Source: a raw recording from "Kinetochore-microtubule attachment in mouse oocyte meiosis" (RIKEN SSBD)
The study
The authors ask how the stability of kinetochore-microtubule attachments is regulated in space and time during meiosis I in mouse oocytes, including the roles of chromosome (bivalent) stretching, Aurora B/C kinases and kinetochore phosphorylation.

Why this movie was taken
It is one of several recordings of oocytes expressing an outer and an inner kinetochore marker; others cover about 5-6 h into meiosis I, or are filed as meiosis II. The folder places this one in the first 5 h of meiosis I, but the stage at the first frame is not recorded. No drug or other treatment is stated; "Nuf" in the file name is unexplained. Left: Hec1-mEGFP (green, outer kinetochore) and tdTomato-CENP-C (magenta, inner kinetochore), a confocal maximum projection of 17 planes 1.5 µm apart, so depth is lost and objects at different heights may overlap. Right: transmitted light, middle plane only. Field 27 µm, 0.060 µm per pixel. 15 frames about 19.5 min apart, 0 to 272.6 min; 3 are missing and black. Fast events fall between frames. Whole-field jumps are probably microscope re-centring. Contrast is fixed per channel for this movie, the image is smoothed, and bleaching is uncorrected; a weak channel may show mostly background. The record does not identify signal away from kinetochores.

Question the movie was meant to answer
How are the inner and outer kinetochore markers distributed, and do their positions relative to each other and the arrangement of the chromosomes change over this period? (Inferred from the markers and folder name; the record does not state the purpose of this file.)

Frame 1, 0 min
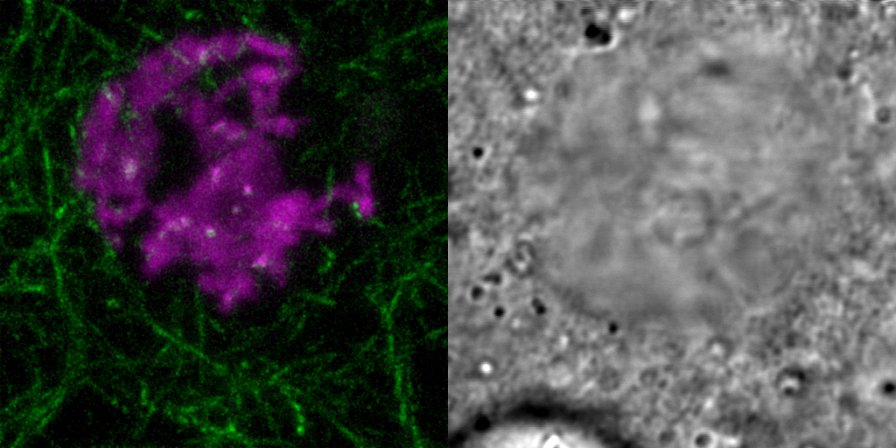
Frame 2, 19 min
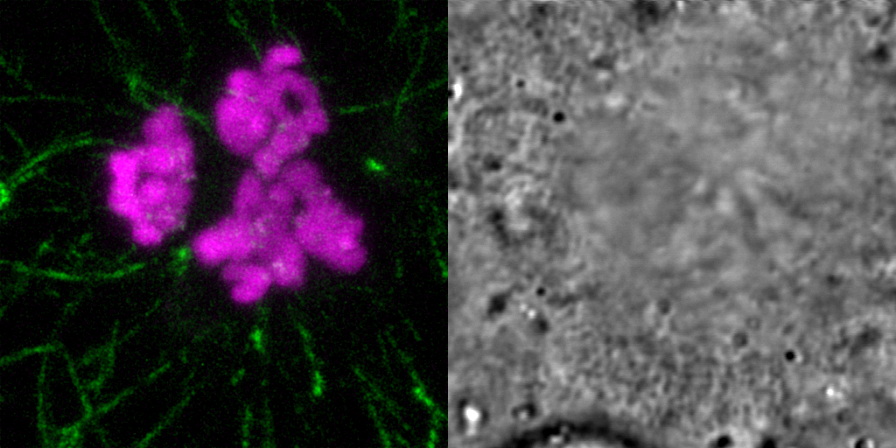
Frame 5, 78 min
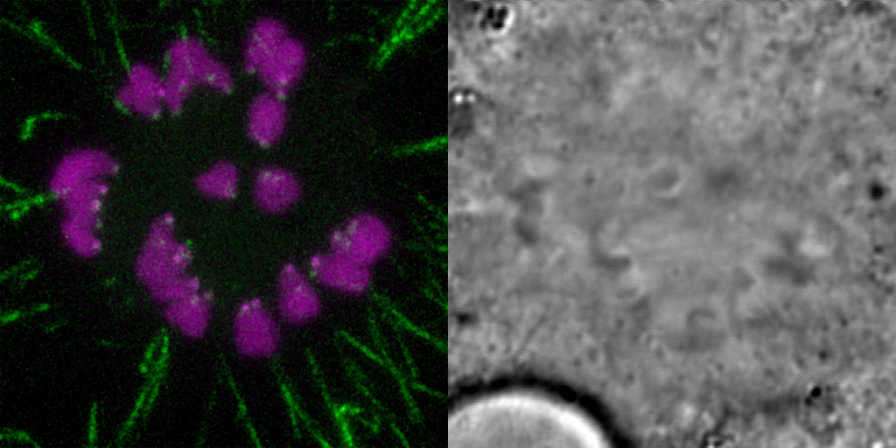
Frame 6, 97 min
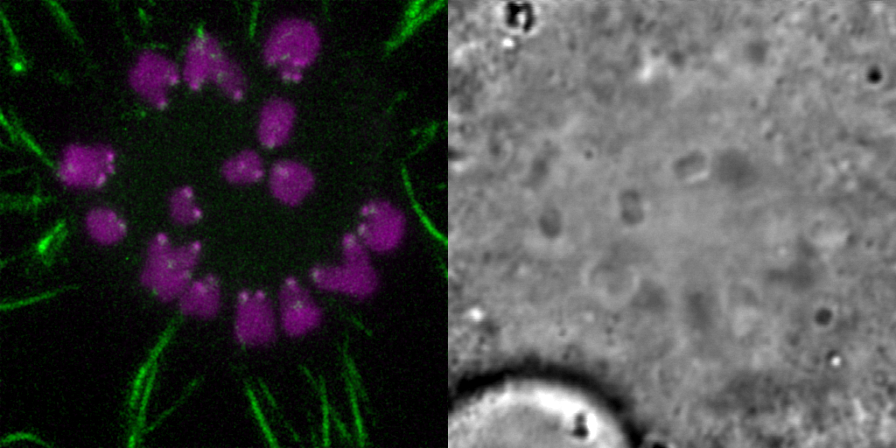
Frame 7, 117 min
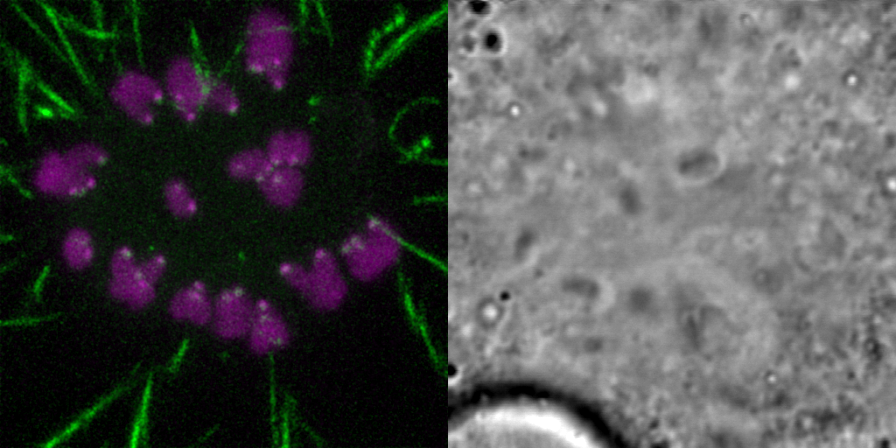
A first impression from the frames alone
Cytoplasmic Hec1 filaments coarsen from a fine mesh into a few thick, roughly radial bundles. Seen: at 0 min Hec1 decorates a dense tangle of thin fibres. By 19 min these are sparser, from 78 min many point toward the chromosomes, and by 234-273 min a few thick bright bundles remain, with a fan on one side. The filament signal becomes locally stronger while CENP-C fades. Established: the Ndc80 complex binds microtubules, and surplus protein could bundle them. Inference: progressive zippering of a fixed pool, either of stabilised microtubules or of Hec1 polymers, with the radial layout copied from the spindle region or from flow around it. The background does not identify this signal.

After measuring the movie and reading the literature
Stray Hec1 fibres thin out as meiosis begins
In four of four mouse egg cells filmed in early meiosis, a fluorescent kinetochore protein also formed fibres outside the nucleus that became sparser with time; they nearly vanished in three cells, while in this one a few brighter fibres pointing toward the chromosomes remained.

Hec1 should mark outer kinetochores. In four of four oocytes filmed in early meiosis I, Hec1-mEGFP also labels filaments in the cytoplasm, and these become sparser. What they are, and why they go, is untested: there is no tubulin label, drug, expression control or raw stack.

In this movie the first reader's description largely holds. Filament density outside the chromosome region falls from 48 to 16 um per 100 um2, with the largest step at nuclear breakdown, a partial rebound by 78 min, and no significant fall under a strict threshold. Survivors about double in contrast and line intensity, and total filament signal has no trend. Orientation is random at 0 min and radial in 11 of 11 later frames. Thickening is marginal, 0.36 to 0.39 um, near the resolution floor. A maximum projection cannot add brightness across depth, though it can feign forks and width.

The sister oocytes narrow the claim. In three of three other 0-5 h movies the filaments nearly vanish, without survivors becoming brighter or thicker. Kinetochore spots there do not fade comparably, although those of L4 dip and recover, which argues against bleaching and focus loss. One 5-6 h oocyte has short rods and one MII oocyte specks. Radial order is clear in L25, weak in L15 and absent in L4. So the repeatable event is loss; coarsening is one oocyte in four.

Zippering fits this oocyte's steady total and forked fibres, but selective loss of dim fibres plus loading of Hec1 onto survivors fits too, and 19.5 min steps cannot separate them. Hence the interpretation is left open here and is contradicted as a general rule.

I tested whether filaments are stripped near chromosomes first. They are lost at every distance, so this gives no support to a chromosome-centred inhibitory zone. The radial layout more simply reflects exclusion by, or flow around, the growing spindle (inference).

The fibres may be cytoplasmic microtubules coated by surplus Hec1, or polymers of Hec1 with co-expressed Nuf2; the same laboratory later co-injected Ndc80-sfGFP and Nuf2. An overexpression side-effect is the default.

The probable source paper could not be opened. The nearest paper read reports Hec1 outside the nucleus before breakdown and at kinetochores afterwards; what is left as new is the filamentous form of the tagged protein and its loss. The finding is a real structure, overstated as coarsening, and mainly a caution for Hec1-mEGFP in oocytes. Tubulin co-imaging, a dose series and nocodazole would decide its nature.

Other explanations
Mechanisms below can act together; percentages need not sum to 100. (1) Zippering of a fixed pool (first reader): about 20% as main process here, about 5% as general rule. For: length falls, line intensity about doubles, total has no trend; Y-forks in frames 8 and 12. Against: total collapses in 3 of 3 sister oocytes, no survivor thickening there; no merging event resolved at 19.5 min; forks also fit splaying; total dips 40% at frame 2. (2) Selective loss of dim fibres: about 40%. For: loose threshold falls, strict does not. Against: the brightest fibres also brighten, 99.5th percentile 81 to 137-164. (3) Loading of new Hec1 onto survivors: about 25%. For: line intensity and diffuse zone signal rise. Against: no expression measure; zone rise may be redistribution. (4) Imaging artefact: below 10% for loss in 4 of 4. Maximum projection cannot add brightness of fibres at different depths, but can feign forks and width; fibres leaving the 24 um stack or re-centred field remain possible. (5) Identity: Hec1-coated cytoplasmic microtubules (about 55%) or Hec1/Nuf2 polymers (about 40%). Curved perinuclear mesh favours the first; short free rods at 5-6 h and no filamentous label on the spindle favour the second.

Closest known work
Nearest: PMC3659288 (opened in part): in GV mouse oocytes most Hec1 lies outside the GV and reaches kinetochores only after GVBD. Same: Hec1 outside the nucleus before breakdown, kinetochores after. Left as new: filamentous form of the tagged protein and its loss over hours; Figure S5A there was not seen, so filaments in it are not excluded. PMC7253481 (opened in part): same lab, Ndc80-sfGFP with Nuf2; no ectopic filaments in passages read. PMC12056248 (opened in part): Hec1-GFP overexpressed in oocytes, Aurora phosphorylation; no filaments in passages read. PMC3030568 (opened in part): EGFP-Hec1 in HeLa stabilises kinetochore fibres and cites lattice binding by the Hec1-Nuf2 head; those bundles are at kinetochores.

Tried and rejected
First filament mask also caught kinetochores inside the chromosome region, so conclusions use skeleton at least 1.5 um outside it. A retry counting only traces of 2 um or more inside the region also failed: it reads 10.3 in the last L4 frame, where no filament is visible (a check against), so the inside count is not used. A first kinetochore count was mostly noise, 150-370 peaks in most frames; replaced by the 30 brightest round spots. One script returned nothing. Bleaching rejected as cause of the loss. The 5-6 h and MII movies have other z-spacing and contrast, so their densities are only indicative. The last literature search was refused.

